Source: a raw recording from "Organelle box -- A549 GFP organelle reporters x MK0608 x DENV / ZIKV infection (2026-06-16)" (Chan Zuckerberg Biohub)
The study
Live human lung adenocarcinoma cells (A549) carry one GFP organelle marker and one mCherry virus reporter. Wells are infected or uninfected and receive MK-0608, which blocks viral genome replication, or its solvent DMSO.

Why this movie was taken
It is one of 16 fields of well C3 (dengue virus, DMSO), part of a systematic collection for comparing infection and drug arms; nobody chose it for what it shows. Top left: GFP-G3BP1, a stress granule marker. Top right: label-free phase, one plane. Bottom left: mCherry pAL40, a dengue infection sensor; from general knowledge, such sensors are anchored in the endoplasmic reticulum and designed to move into the nucleus when cut by the viral protease. Bottom right: merge, GFP green, mCherry magenta. Spinning-disk confocal, 0.353 µm per pixel. Four frames, at 0, 6, 12 and 18 h after the first; filming began a few hours after virus was added, dose not given. GFP is a maximum projection that may miss part of the cells' depth. Gamma is 0.7, contrast fixed, and bright parts may saturate; bleaching, drift and focus are uncorrected. Cells may move, divide or detach unseen between frames.

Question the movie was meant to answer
In dengue-exposed cells without the drug, do the distributions of G3BP1 and the sensor change over 18 h, and in which cells?

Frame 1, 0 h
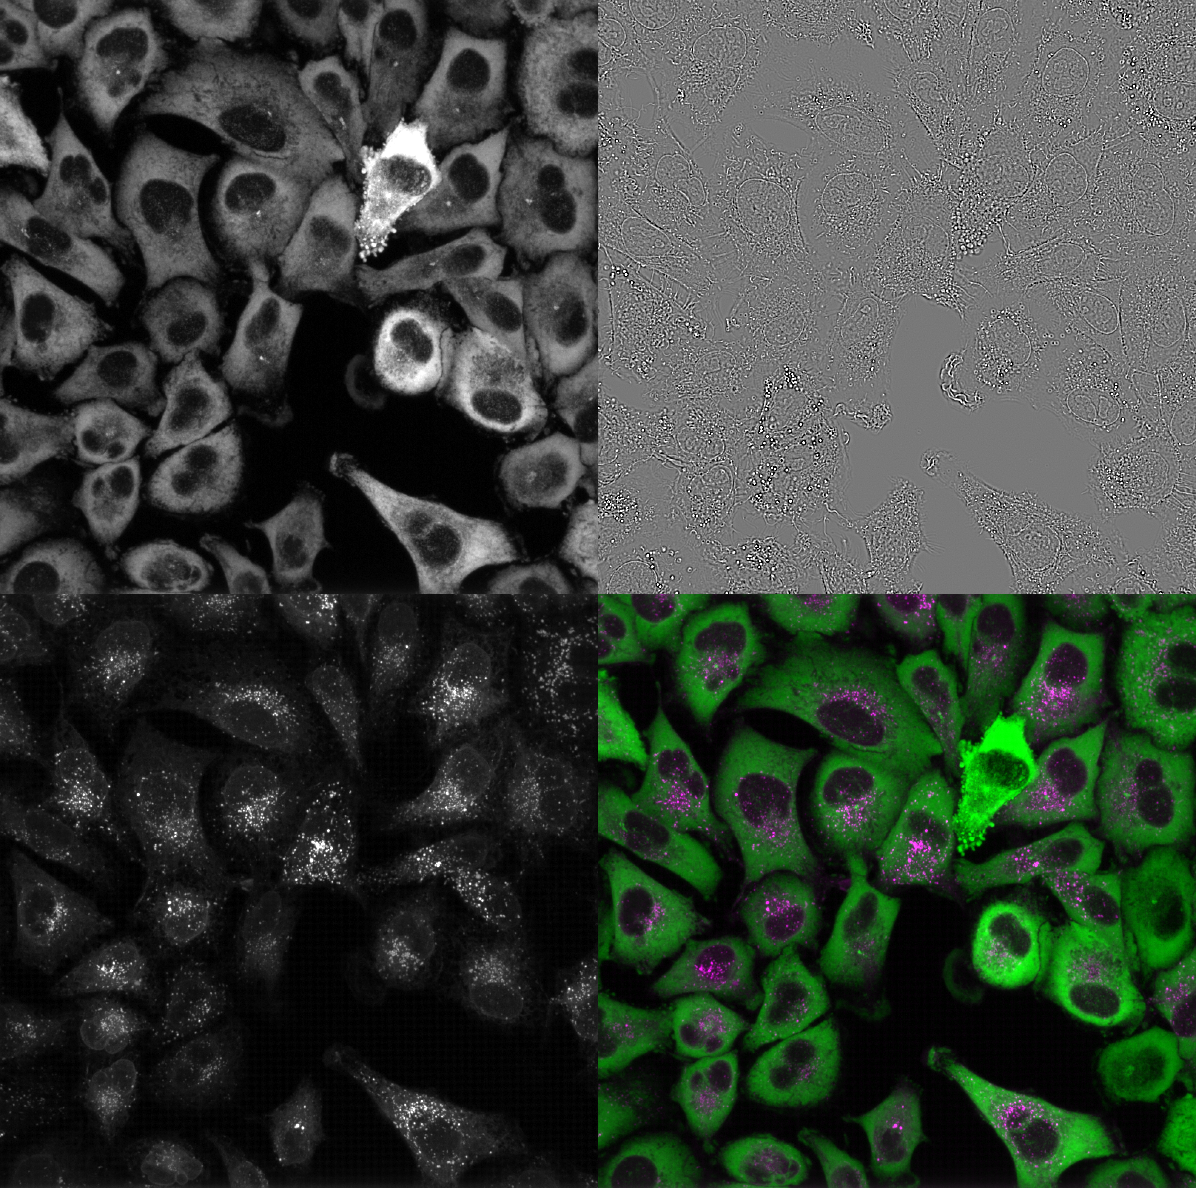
These A549 cells are an epithelial lung cancer line exposed to dengue a few hours ago, with no drug to stop the virus copying its RNA. G3BP1 is an RNA-binding protein that normally stays dissolved in the cytoplasm. When stress stalls translation, it condenses with untranslated mRNA into stress granules, which dengue and Zika suppress in other cells (PMC5225315). The sensor should stay on ER membranes until viral protease, made only after viral RNA is translated, frees its mCherry to enter the nucleus. The movie therefore asks which cells build up protease, and whether G3BP1 condenses in them.

For now nearly all cells look unstressed: G3BP1 fills the cytoplasm smoothly and is largely kept out of the nuclei. Several cells hold one or a few small G3BP1 dots, too sparse to call a stress granule response and also present in uninfected wells. One cell with far more G3BP1 than its neighbours carries rounded surface blebs, but it is spread with an intact nucleus, so the blebs alone do not show that it is dying; it has too little sensor to judge infection. The sensor sits mainly in puncta beside nuclei, probably mCherry accumulated in lysosomes or aggregates, over a dim cytoplasmic pool. Several nuclei show a thin sensor rim, as expected of a protein anchored in the ER, which is continuous with the nuclear envelope. Signal over the nuclei is faint and no higher than in uninfected wells, so sensor activation is not yet evident.

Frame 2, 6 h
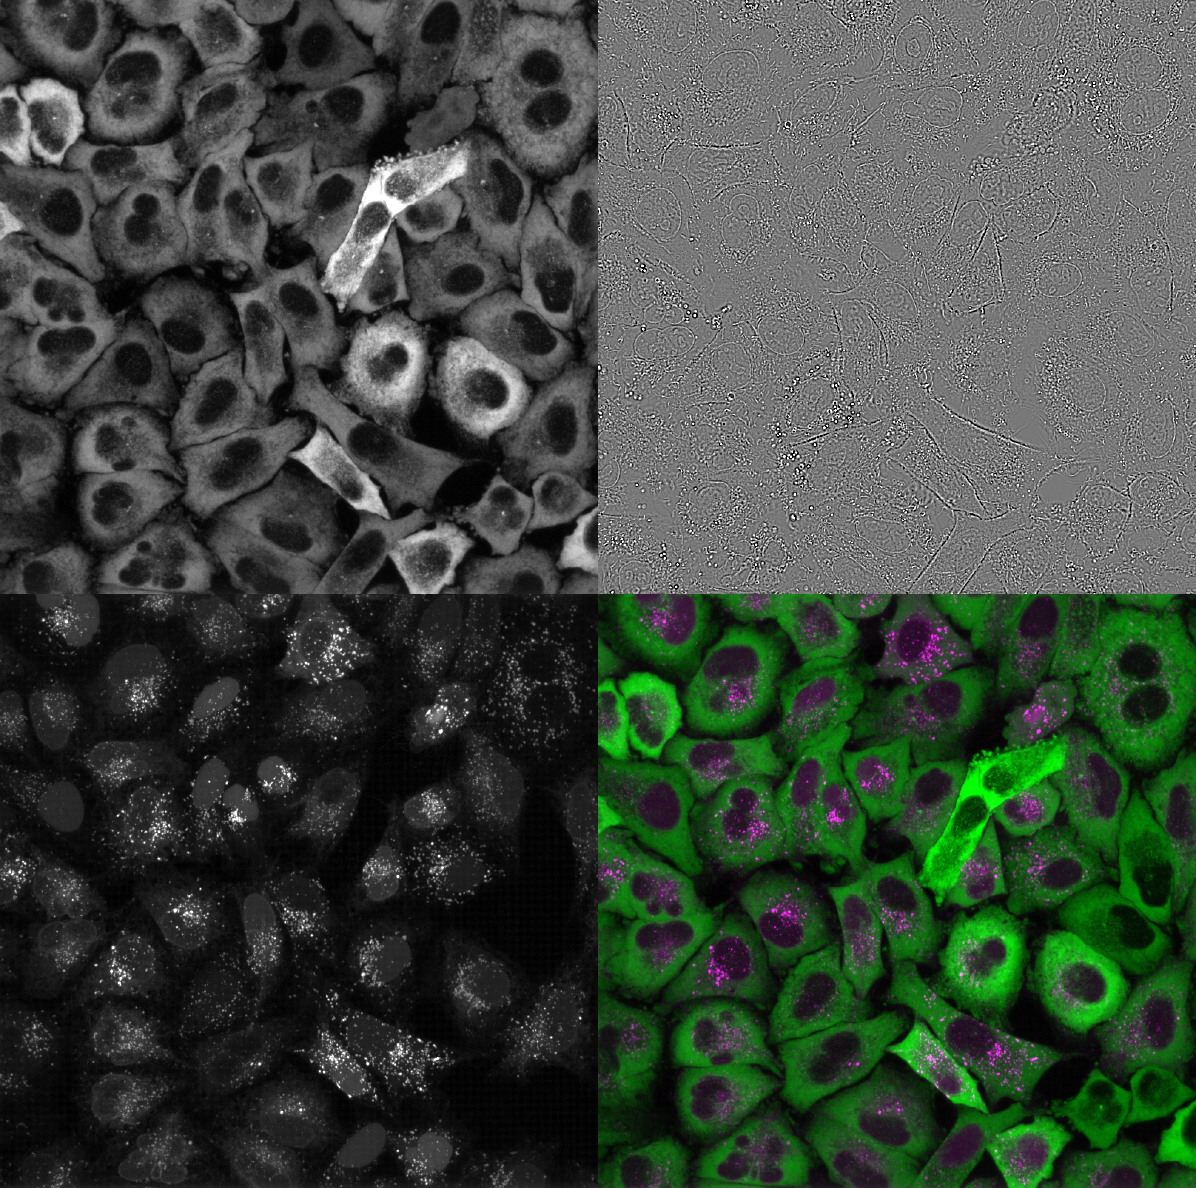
A first group of cells has probably now made enough dengue protease to cut the sensor. In about one nucleus in six, mCherry fills the interior evenly and exceeds almost anything seen in uninfected wells of the same experiment, and weaker filling is visible in others. Freed mCherry would accumulate there through nuclear import. The response is uneven: the large binucleate cell toward the upper right keeps dark nuclei ringed by puncta, as expected if it is uninfected or at an earlier stage. Puncta persist in responding cells too, so much of that mCherry probably sits in a pool the protease does not release. Uninfected nuclei stay at their starting level at this time, so background cleavage is unlikely to explain the bright ones.

G3BP1 stays smooth in the cytoplasm even where nuclei have filled, so sensor activation has not brought visible stress granule assembly. Where one blebbing, G3BP1-rich cell lay, two joined cells now share its high G3BP1 and scant sensor, probably daughters of an unseen division. One of them still carries blebs, so blebbing here goes with a living cell. Cells have also occupied most of the open gap.

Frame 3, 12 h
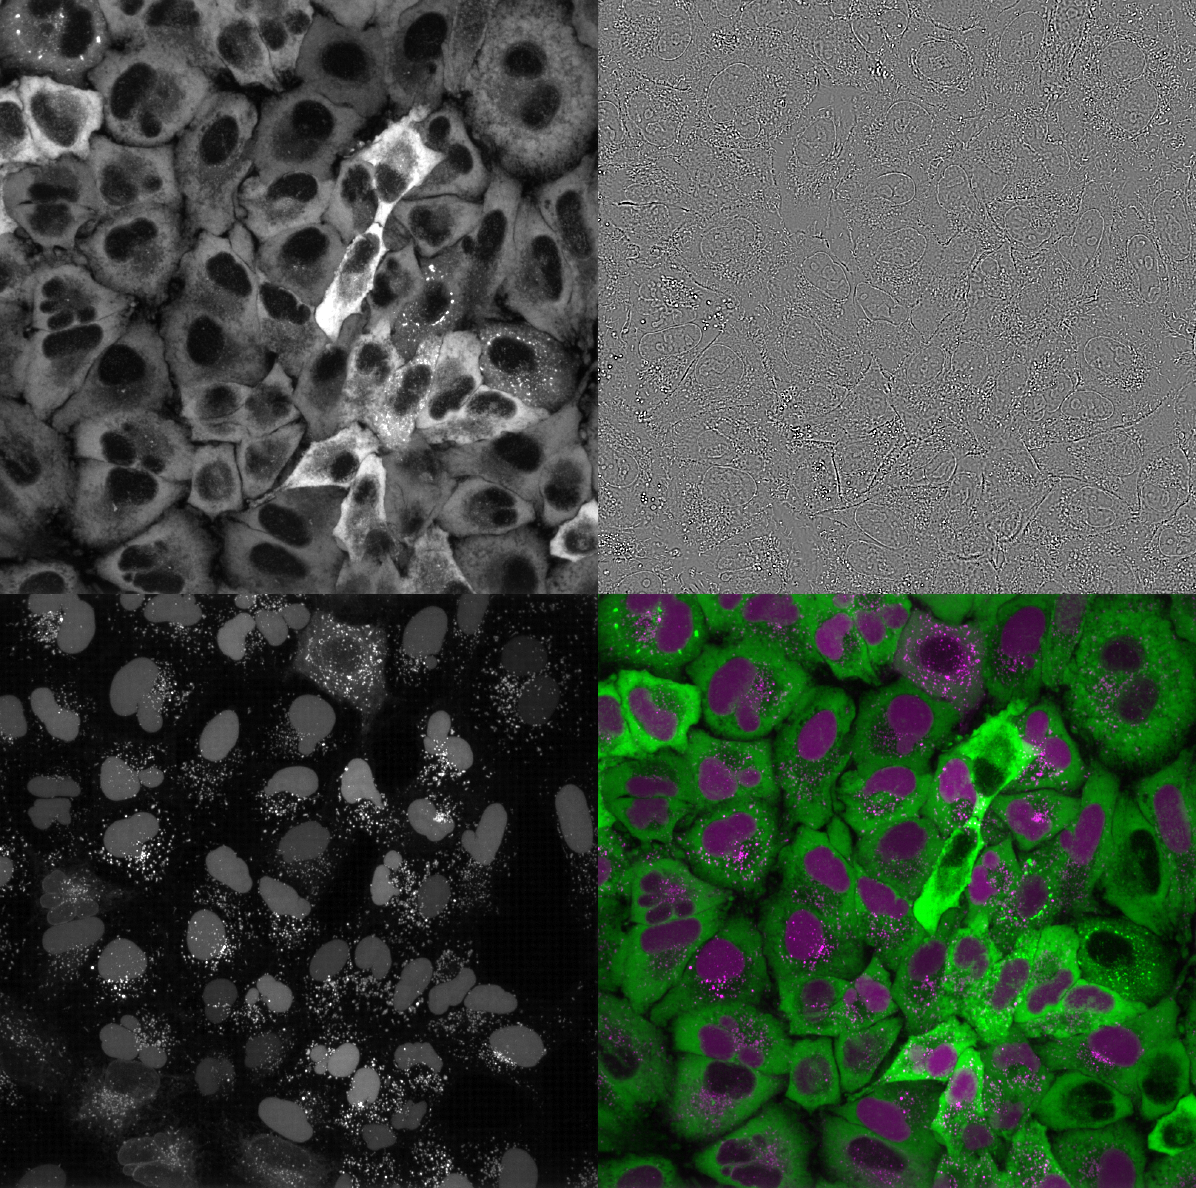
Dengue protease has probably now cut most of the released sensor in the majority of cells: nuclei stand out evenly bright while the diffuse cytoplasmic pool has nearly vanished, as expected if mCherry moved from ER to nucleus. Puncta still persist. A few cells lag, such as one near the top and several toward the lower left, which keep sensor in the cytoplasm around darker nuclei. The binucleate cell's nuclei are now faintly filled, favouring late infection over none.

A new event is G3BP1 condensation in about four cells, as scattered dots or a ring around the nucleus, resembling stress granules. Three have sensor-filled nuclei; the fourth has too little sensor to judge. Translation may have stalled there, but the trigger is not reported here: in hepatoma cells dengue activates PKR, the double-stranded RNA sensor, without eIF2α phosphorylation or granules (PMC5225315). Most sensor-positive cells keep G3BP1 smooth, so protease activity alone does not predict granules. Some G3BP1-rich cells now lie in larger clusters, probably after unseen divisions.

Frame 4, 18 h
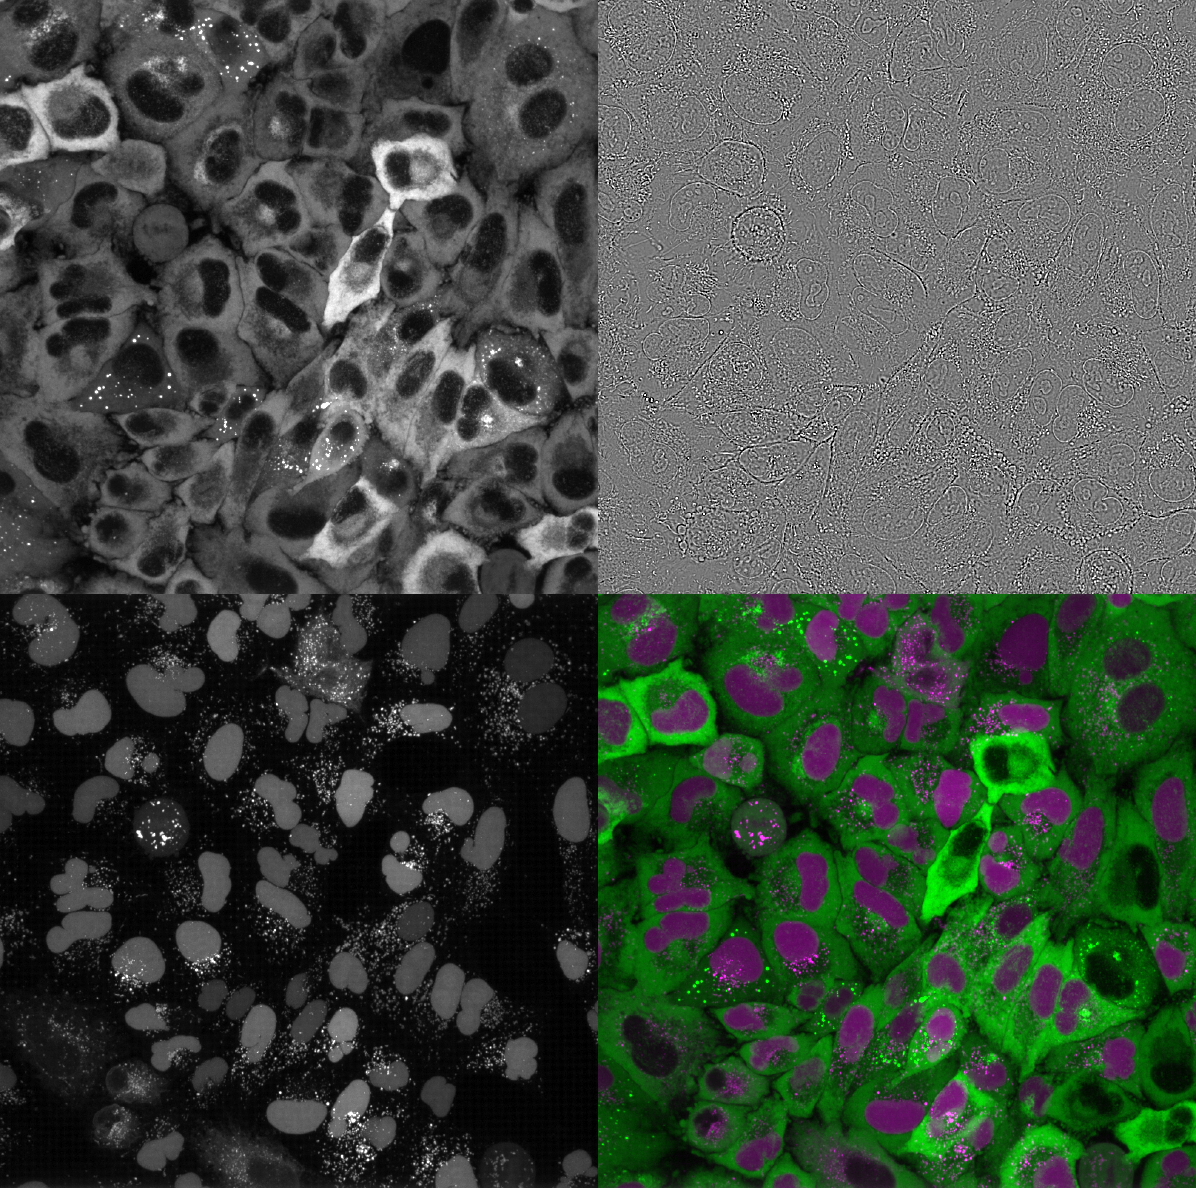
Stress granule assembly is spreading: roughly ten cells now hold scattered G3BP1 granules, against about four at 12 h, and several more carry G3BP1 clumps or crescents pressed against the nucleus. In one toward the left, smooth at 12 h, G3BP1 has gathered into large round granules over a dim cytoplasm, and its nucleus is full of sensor. The binucleate cell has gained small dots while its nuclear sensor is still well below its neighbours', so granules do not need the strongest sensor signal. The sensor-poor cell has granules again, though six hours could hide their dissolving and reforming. Most sensor-positive cells still lack granules, so a later trigger, still unidentified, probably differs between cells. The uninfected fields show no comparable granules.

Many nuclei are bent around a hazy G3BP1-containing zone. Flaviviruses gather ER into perinuclear replication compartments in other work (PMC10754076), but uninfected nuclei are just as lobed at this time, so the bending needs no viral cause. The bright juxtanuclear clumps are the part that uninfected cells lack.

The laggard near the top still shows no nuclear filling: its place is now held by what are probably two daughters, both with sensor in the cytoplasm around darker nuclei. Several lower-left cells lag too. A rounded cell is probably in metaphase, with a faint midline bar and sensor spread throughout, as nuclear envelope breakdown would allow, and a second at the lower edge looks alike, so some cells in this well still enter division.

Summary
Dengue RNA is translated at the ER, and the viral protease made there should cut the ER-anchored sensor, freeing mCherry to enter the nucleus. At 0 h nuclei carried only faint sensor, as in uninfected wells, and G3BP1 was smooth in the cytoplasm. Counting nuclei above almost all uninfected ones, about 16% were filled at 6 h, 64% at 12 h and 65% at 18 h. In responding cells the diffuse cytoplasmic pool had nearly vanished by 12 h, so cleavage and import had probably gone almost to completion there. Timing varied: the binucleate cell's nuclei filled faintly only by 12 h and kept rising, while a cell near the top, probably since divided, and several lower-left cells still had sensor outside darker nuclei at 18 h.

G3BP1 responded later and in fewer cells. It stayed smooth at 6 h, condensed in about four cells by 12 h, and formed scattered granules in roughly ten at 18 h, with juxtanuclear clumps in several more. These condensates resemble stress granules, which form when translation stalls; the movie does not report the trigger. The cells filled the open gap, and two were probably in metaphase at 18 h, so infection had not visibly halted the culture.

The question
Yes, both distributions change. The sensor moves from cytoplasm to nucleus in most cells between 0 and 12 h; by 18 h hardly more cells have joined, though filled nuclei brighten further. G3BP1 condenses in a minority at 12 and 18 h, mostly in cells with sensor-filled nuclei. One cell near the right side has granules at both times but too little sensor to classify, and most sensor-positive cells never show granules in these frames.

The other arms support a dengue cause. In three uninfected fields, two with solvent and one with MK-0608, nuclear sensor stayed at baseline for 18 h and no scattered granule response appeared. A second field of this well repeated both changes, with fewer granule cells. In one infected field with MK-0608, nuclear filling was delayed and partial (about 17% of nuclei at 12 h, 47% at 18 h) without a clear granule response, so cleavage can start with little replication while granules may need more. These are few fields, and fields of one well are not independent replicates. Six-hour gaps also hide short-lived granules, the exact order of events, and many cell identities.

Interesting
1. High G3BP1 does not predict condensation. The G3BP1-rich pair at the upper left has sensor-filled nuclei at 12 and 18 h yet stays smooth, while dimmer cells form granules. Viral RNA load may set the threshold. PKR is a candidate, but dengue activated it in hepatoma cells without eIF2α phosphorylation or granules (PMC5225315), so granules here are somewhat unexpected. I am fairly sure of the pattern, not the cause. Staining double-stranded RNA, phosphorylated eIF2α and a second granule protein such as eIF3B, and deleting PKR, would test it.

2. Nuclei become lobed or indented around a perinuclear zone, but uninfected nuclei do so equally by 18 h, so crowding or failed divisions suffice. Brighter juxtanuclear G3BP1 clumps do appear only in infected, undrugged fields among those compared. They could be granules or G3BP1 gathered at replication compartments. Staining NS3 and double-stranded RNA together with G3BP1 would separate these.

3. Sensor puncta persist after the diffuse pool empties, so some mCherry seems inaccessible to protease. Uninfected cells have the same puncta, so dengue does not create them. Red fluorescent proteins can be cut from their partners and accumulate in lysosomes in other systems (PMC10085801), which is likely here but unproven. LAMP1 staining, or an antibody to the sensor's ER anchor, would test it.

